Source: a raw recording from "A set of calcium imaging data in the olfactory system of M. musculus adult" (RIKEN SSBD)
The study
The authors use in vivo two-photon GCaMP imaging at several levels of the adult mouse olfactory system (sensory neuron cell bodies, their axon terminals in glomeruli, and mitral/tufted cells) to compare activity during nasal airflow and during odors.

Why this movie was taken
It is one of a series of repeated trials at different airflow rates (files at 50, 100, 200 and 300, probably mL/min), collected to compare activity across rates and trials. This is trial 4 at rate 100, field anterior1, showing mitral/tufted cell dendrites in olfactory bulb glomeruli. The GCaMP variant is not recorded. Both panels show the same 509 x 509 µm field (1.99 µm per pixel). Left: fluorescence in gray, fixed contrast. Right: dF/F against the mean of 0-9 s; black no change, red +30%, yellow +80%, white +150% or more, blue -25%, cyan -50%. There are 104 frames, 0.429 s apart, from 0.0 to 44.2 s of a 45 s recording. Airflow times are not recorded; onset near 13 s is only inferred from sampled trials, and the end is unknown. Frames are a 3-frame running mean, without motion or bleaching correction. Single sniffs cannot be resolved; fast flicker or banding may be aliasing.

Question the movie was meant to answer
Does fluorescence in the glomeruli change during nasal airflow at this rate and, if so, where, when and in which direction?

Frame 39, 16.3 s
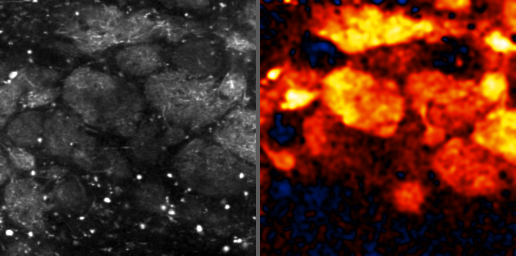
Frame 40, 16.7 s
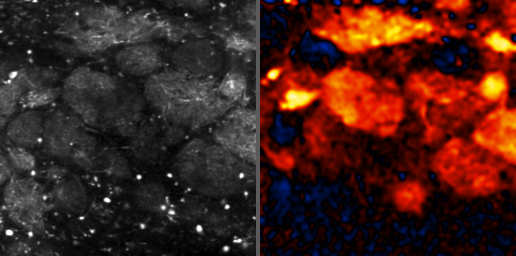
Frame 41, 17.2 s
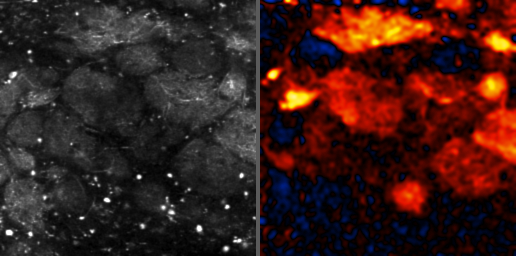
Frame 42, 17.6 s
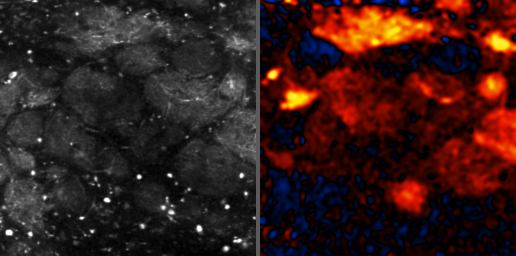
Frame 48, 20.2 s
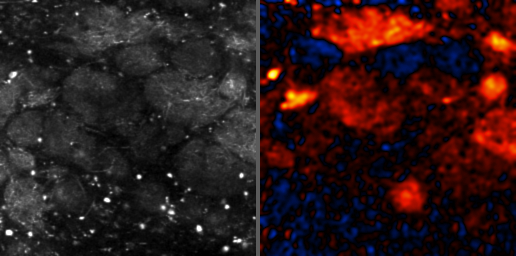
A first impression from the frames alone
A glomerulus that misses the onset burst, sits slightly low early in the presumed airflow, then responds only after the others collapse. Frames: it stays within about 6% of baseline at 13.3-13.7 s. A patch at its position is weakly below baseline around 16.3-17.2 s, which the notes did not report. It first rises at about 23 s, peaks near 24% at 27.5 s and lingers at 10-14% into the thirties. Notes: the late rise recurs in every other trial compared, peaking at 26-30 s. Inference: this is an almost inverted response, like an OFF or rebound channel. Release from inhibition, slow sensory input or a changed breathing pattern after airflow could each cause it. The rise begins slightly before the collapse, which argues against a pure OFF response.

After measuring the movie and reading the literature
One glomerulus lights up when airflow seems to end
In one mouse's olfactory bulb, one input cluster showed little signal of its own while its neighbours were active, apparently during nasal airflow, then brightened for many seconds around the time they switched off, in all six trials examined.

What cannot be tested comes first. Flow times and breathing were not recorded, no trial without flow or with another duration was available, and the sensory terminals of this glomerulus were not seen. The cause and the lock to the end of flow are therefore inferred.

What is seen is one glomerulus, in one field, in six trials. Most glomeruli brighten at about 13 s, settle and, in the five trials at rates 100-300, fall to half by 23.6 s. The glomerulus at the left edge stays near baseline at 17-21.5 s and is raised at 25.5-30 s in 6 of 6 trials: 23-29% at rates 50, 100 and 200, 57% in the single rate-300 trial. In the main movie it peaks at 35% against a noise SD of 2.25%. No equally sized disc elsewhere matches it in any movie.

Could processing have made this? The 3-frame mean smears timing by about half a second but cannot make a rise lasting ten seconds. The 0-9 s baseline is quiet. Drift is at most 0.4 px. The fixed display range and an unknown detector offset affect the percentages, not the direction. Neighbour light probably does explain most of the small apparent onset burst, which grows outwards in 6 of 6, whereas the late signal drops outside the glomerulus in 6 of 6.

The reported early dip is not supported: the main trace was equally low before the flow, and the six-trial change is -0.1 points (p=0.88). "Little driven, then on" is a better description than "inverted".

Several measurements go against an OFF response. In 2 of 6 trials (main and 100_2) the rise starts while the others are still at 90% or more; it is present at the glomerulus centre, so it is not neighbour light, and its steepest part comes 2-3 s after the others have halved. Slow calcium decay may hide an earlier end of flow, but by an unknown amount. I keep an end-of-flow response at about 62%, with a fixed delay from onset at about 22%. The abrupt exchange at rate 300 is one trial.

Release from neighbouring activity is weakened by the missing dip and by one rate-50 trial in which a large neighbour had already returned to baseline; another glomerulus stayed active, so this is not decisive.

The nearest paper opened, PMC3578271, shows OFF responses to odours in single juxtaglomerular neurons, with the duration control lacking here. What is left as new is a whole M/T glomerulus doing something similar around the apparent end of airflow. The likely source paper was not readable and may already show it.

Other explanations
Probabilities sum with the main reading. (1) Fixed delay of about 10 s from onset, about 22%. For: one apparent duration; early or gradual rise in 2-4 of 6. Against: sharp exchange at 300, one trial only. (2) Another slow process, such as a drift in breathing or brain state after onset, about 10%. For: late activity outlasts 40 s at some level. Against: same window in 6 of 6. (3) Spontaneous fluctuation, about 2%: against, 6 of 6. (4) Motion, focus, bleaching, haemodynamic or display artefact, about 4%: shifts within a movie are at most 0.4 px, registered and raw traces agree within about 3 points, no saturation or repeated frames; glomerulus-shaped and unmatched elsewhere. Mechanisms inside the main reading, all untested: sensory or breathing offset about 30%; release from inhibition about 20%; undecided about 12%. Against release from neighbouring M/T activity: no dip in the six-trial mean, and at rate 50 (1 trial) neighbour B was at 0.5% by 19-22 s while G rose only at about 24 s. But another glomerulus (D, x=150, y=196) stayed active in that trial, so other sources of inhibition remain, and GCaMP may miss silencing of a quiet cell.

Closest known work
PMC3578271 (passages opened), nearest: mouse juxtaglomerular neurons with OFF calcium responses to odour offset, shown to follow offset by varying duration; 4 of 7 odour-inhibited neurons showed rebound firing. Same: OFF-type activity in the glomerular layer. Differs: odours, single juxtaglomerular cells, and it has the duration test missing here. Left as new: a whole M/T glomerulus with a late response around the apparent end of airflow, one glomerulus in 6 of 6 trials. PMC3027679 (passages opened): rat, 12 of 45 mitral cells changed firing with deodorised airflow; no post-flow response in the passages read. PMC13116878 (passages opened): states airflow responses in about 50% of sensory-axon glomeruli and about 80% of mitral-cell glomeruli; no offset response in the passages read. PMC6397952 (passages opened): M/T cells selective for odour increases or decreases; not airflow. PMC8059884 (search opening only): diverse timing of glutamate input to M/T dendrites.

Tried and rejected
Early suppression: rejected on six-trial comparison. It is negative in the main movie at 17-21.5 s (-1.8%) and after subtracting 0.7 x surround in all six (-1.2 to -10.3%), but that subtraction also makes the burst -9 to -17.5% and is probably too strong; a weak dip hidden by neighbour light is not excluded. Large real onset burst: not supported by the radial test. Early 22-23.5 s rise as neighbour light: rejected in main and 100_2, which counts against a pure OFF response. Rate grading: rejected for 50-200. Uniqueness: a weaker patch near x=218, y=219 is also larger late (late against flow 15 and 6% in main, 28 and -11% at 300), as is a region near x=56, y=40. D is sustained in flow and larger late only at 300 (81 against 67%). Not separately tested: a bright spot near x=57, y=31, and whether the bumps near 38-40 s in several trials are stimulus-related.

